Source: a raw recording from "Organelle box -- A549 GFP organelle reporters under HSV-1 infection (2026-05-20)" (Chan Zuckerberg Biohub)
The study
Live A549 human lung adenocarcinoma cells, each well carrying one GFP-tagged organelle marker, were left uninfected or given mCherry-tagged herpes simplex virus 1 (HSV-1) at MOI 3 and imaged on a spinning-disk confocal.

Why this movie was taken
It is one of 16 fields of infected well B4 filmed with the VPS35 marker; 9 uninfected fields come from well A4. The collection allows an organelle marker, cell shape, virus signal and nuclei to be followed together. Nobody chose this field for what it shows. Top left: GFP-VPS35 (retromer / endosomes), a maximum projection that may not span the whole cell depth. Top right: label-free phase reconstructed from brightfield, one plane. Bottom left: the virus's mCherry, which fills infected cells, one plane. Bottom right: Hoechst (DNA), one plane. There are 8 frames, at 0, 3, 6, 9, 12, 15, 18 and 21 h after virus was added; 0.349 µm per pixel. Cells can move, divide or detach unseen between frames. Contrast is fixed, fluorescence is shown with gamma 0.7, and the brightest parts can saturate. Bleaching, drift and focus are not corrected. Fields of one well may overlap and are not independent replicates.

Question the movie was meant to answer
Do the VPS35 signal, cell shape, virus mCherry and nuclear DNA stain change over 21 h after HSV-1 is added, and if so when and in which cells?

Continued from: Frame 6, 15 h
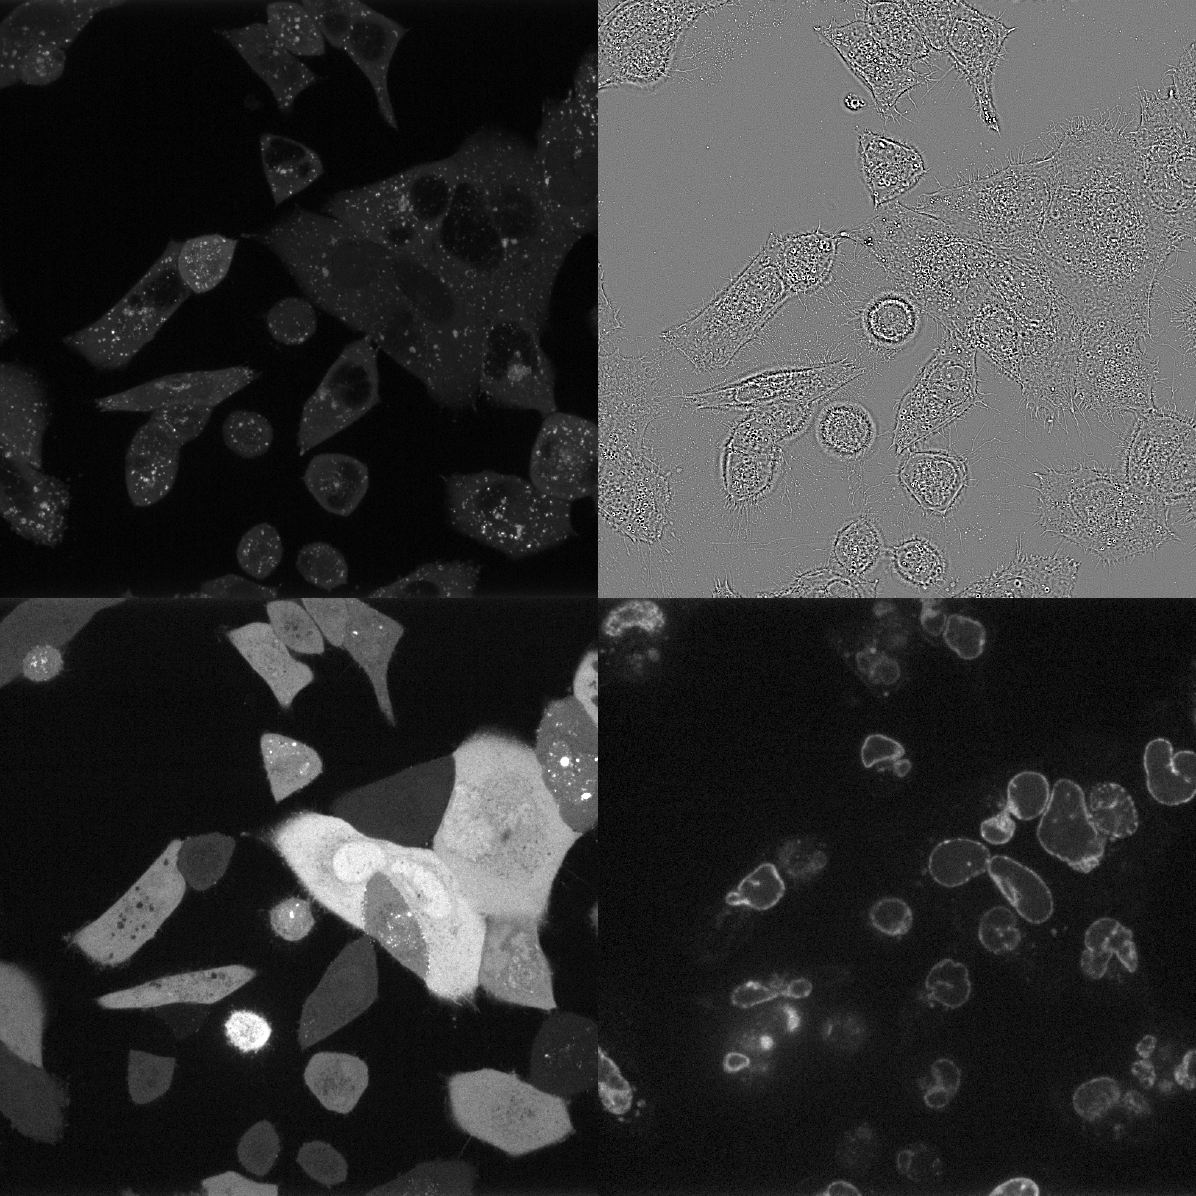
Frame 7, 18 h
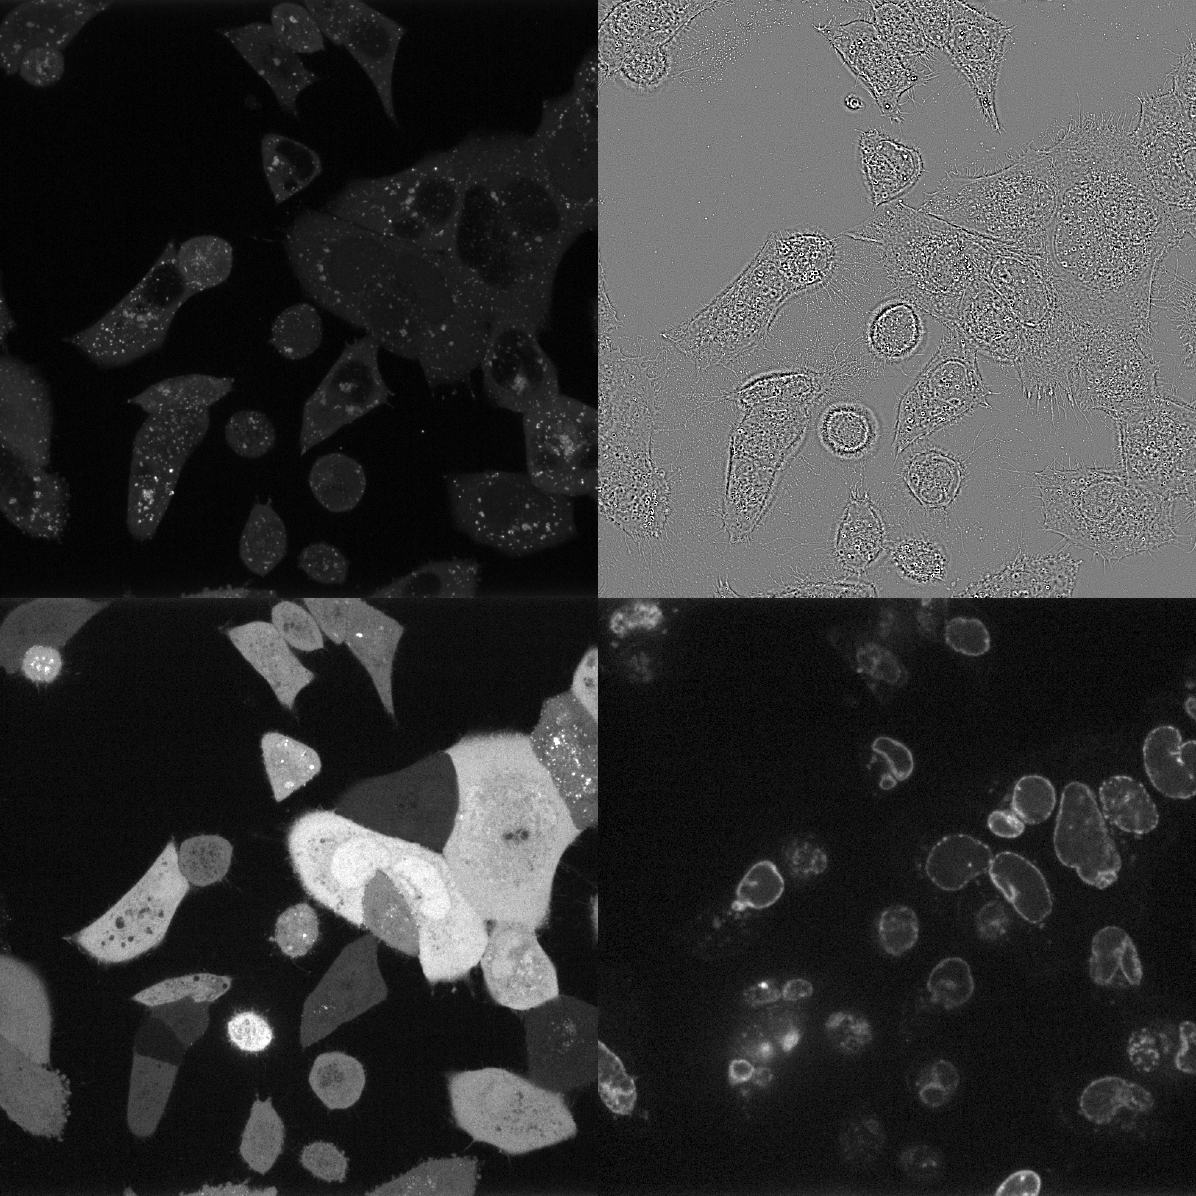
Infected cells are still accumulating viral product while some pull in, so late infection here is patchy rather than a uniform collapse. Late starters gain most in proportion: the cell at the lower left edge and the two lower round cells rise about 2.5-fold. The round cell at the upper left and the longer elongated cell gain most in absolute signal. The lower-left cell's margin becomes blebbed, which suggests cortical stress or early death. The shorter elongated cell contracts, and the angular cell at the sheet's lower edge rounds up as its mCherry rises; meanwhile the dim cells below the elongated one lengthen.

Compartments excluding mCherry enlarge in the longer elongated cell and appear in its round neighbour, favouring progressive vacuolation.

Loss of the nuclear barrier is spreading. A rounded cell below the sheet loses its perinuclear VPS35 cluster, and in the same interval GFP fills its nucleus, going from about half the cytoplasmic level to equal. The two changes together suggest that retromer comes off membranes as the envelope leaks, although in a round cell overlying cytoplasm adds to the projected signal. The flat lower-right cell shows a similar nuclear filling while it keeps some bright puncta, about half as many as at 15 h.

The fused central cell withdraws its pointed end and its mCherry nearly levels off.

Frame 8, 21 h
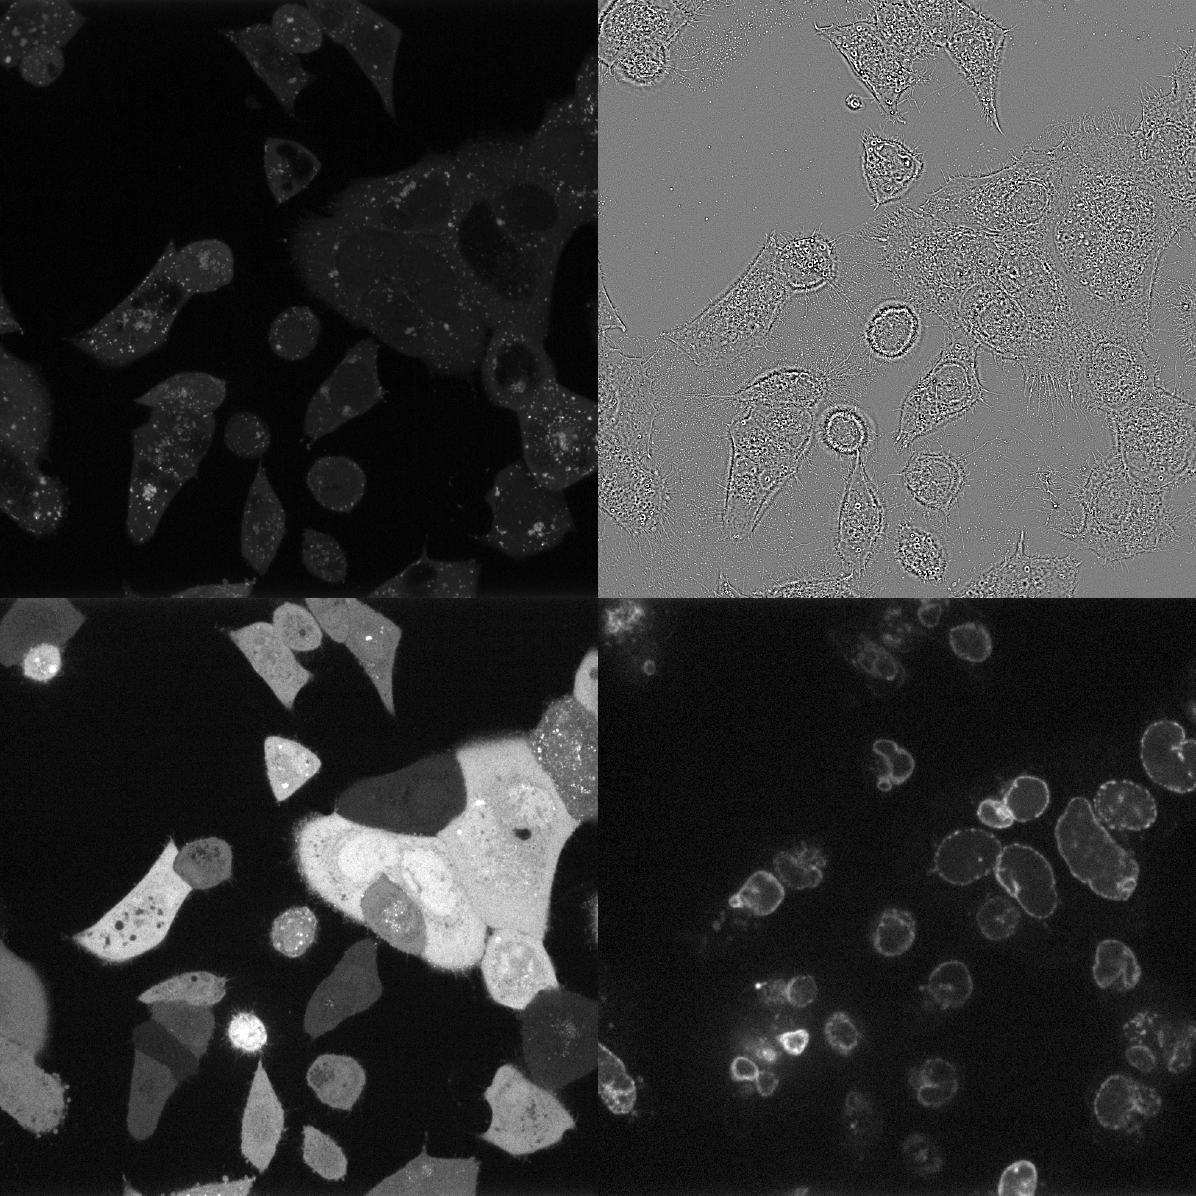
Viral product now changes unevenly from cell to cell: the longer elongated cell still brightens, while the fused central cell has stopped rising and its cytoplasm dims slightly. The large flat cell gains a little, so their mCherry levels converge and their border fades. Since the central cell most likely formed by fusion between 6 and 9 h, the two may now be joining as well, though coincidental change or overlapping edges could look the same. Dim neighbours keep sharp borders, so fusion is selective rather than general. mCherry is now enriched in one nucleus of the large cell, as happened earlier in the central cell, though focus may contribute; both large-cell nuclei still exclude much of the GFP.

The weakly mCherry-positive angular cell loses its perinuclear VPS35 cluster just as GFP enters its nucleus, rising from about 0.3 to 0.8 of the cytoplasmic level. Its low, steady mCherry rules out bleed-through there and again shows that VPS35 change does not follow reporter level. The lower-right cell contracts, leaving strands on the substrate; its remaining bright puncta gather near a nucleus that no longer excludes GFP. A lower round cell has extended further into a spindle.

Hollow nuclei persist, some with beaded rims. Chromatin therefore stays marginalised without general nuclear collapse by 21 h, even where the barrier to GFP has failed.

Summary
Retromer sorts cargo at endosomes, while HSV-1 uses the nucleus for replication and cell membranes for envelopment. At 0 h the A549 cells formed a flat, adherent sheet with bright VPS35 puncta and no detectable mCherry. By 3–6 h the sheet had separated, many cells had retracted or rounded, and mCherry had appeared in a few. Viral expression then rose on staggered schedules: it climbed steeply in the large flat cell and the central cell by 9–12 h, and reached nearly every cell by 15 h at very different levels. The large cell probably took in a neighbour by 6 h, and the central binucleate cell most likely formed by fusion between 6 and 9 h. Hoechst-stained rims around paler nuclear interiors appeared by 6 h and were widespread from 9 h. They probably reflect host chromatin displaced by replication compartments. Bright VPS35 puncta became sparse in the lead cells by 12 h and declined in the lower-right cell by 18 h. From 15 h, nuclei in one cell after another stopped excluding GFP-VPS35. Several cells respread, and most remained attached at the end, so infection progressed without uniform collapse.

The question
Yes, with limits. mCherry is absent at 0 h, barely detectable in three cells at 3 h, amplifying at 9–12 h and nearly universal but unequal at 15–21 h. Shape changes are clear at 3–6 h, precede detectable mCherry in many cells and partly reverse. Hoechst changes from textured to rimmed between 3 and 12 h, including in cells with little mCherry. Bright VPS35 puncta per cell area fall by about two-thirds over 21 h and the cytosolic haze by half, but neither order nor extent follows mCherry consistently. Two uninfected fields show no mCherry, spread into their gaps, divide, keep textured nuclei, and lose only about 15–25% of their bright puncta and a quarter of the haze. Bleaching can therefore explain part of the VPS35 decline but not most of it, and the shape and chromatin changes go with infection. Two other infected fields change alike. The comparison is still one infected well against one uninfected well, and rounding and focus blur individual cells.

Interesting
First, the sheet retracts before most cells express visible mCherry, then several cells respread. Uninfected fields expand meanwhile, which argues against a general effect of imaging; an early response to virus, or something in the inoculum, is likelier. UV-inactivated virus, mock inoculum and early viral-protein staining would separate these.

Second, selected infected cells fuse. The central cell holds one nucleus from an mCherry-positive cell and one from an mCherry-dark neighbour in evenly filled cytoplasm; both nuclei later gain mCherry and admit GFP together. Its border with the large cell fades at 21 h. Mutations in HSV-1 gB, gK or UL20 can make a virus syncytial (PMC13556964), but this strain is not stated. I am fairly sure of the central fusion, less sure of the others. A membrane label, photobleaching across the borders and frames every few minutes would test them.

Third, late loss of nuclear exclusion of GFP-VPS35 is widespread: median nuclear GFP rises from about 0.3 to 0.7 of the cytoplasmic level and stays near 0.3 in uninfected fields. In two cells it came in the same 3 h as loss of the perinuclear VPS35 cluster. Bleed-through does not explain it in weakly mCherry-positive cells; overlying cytoplasm may contribute in round ones. HSV-1 damages nuclear pores in other work (PMC6584977). Single planes through the nucleus, lamin staining and an inert nuclear-exclusion probe would test a leaky envelope.

Compartments that exclude mCherry also enlarge in the longer elongated cell from 15 h; their identity needs LAMP1, dextran-uptake and neutral-lipid labels.

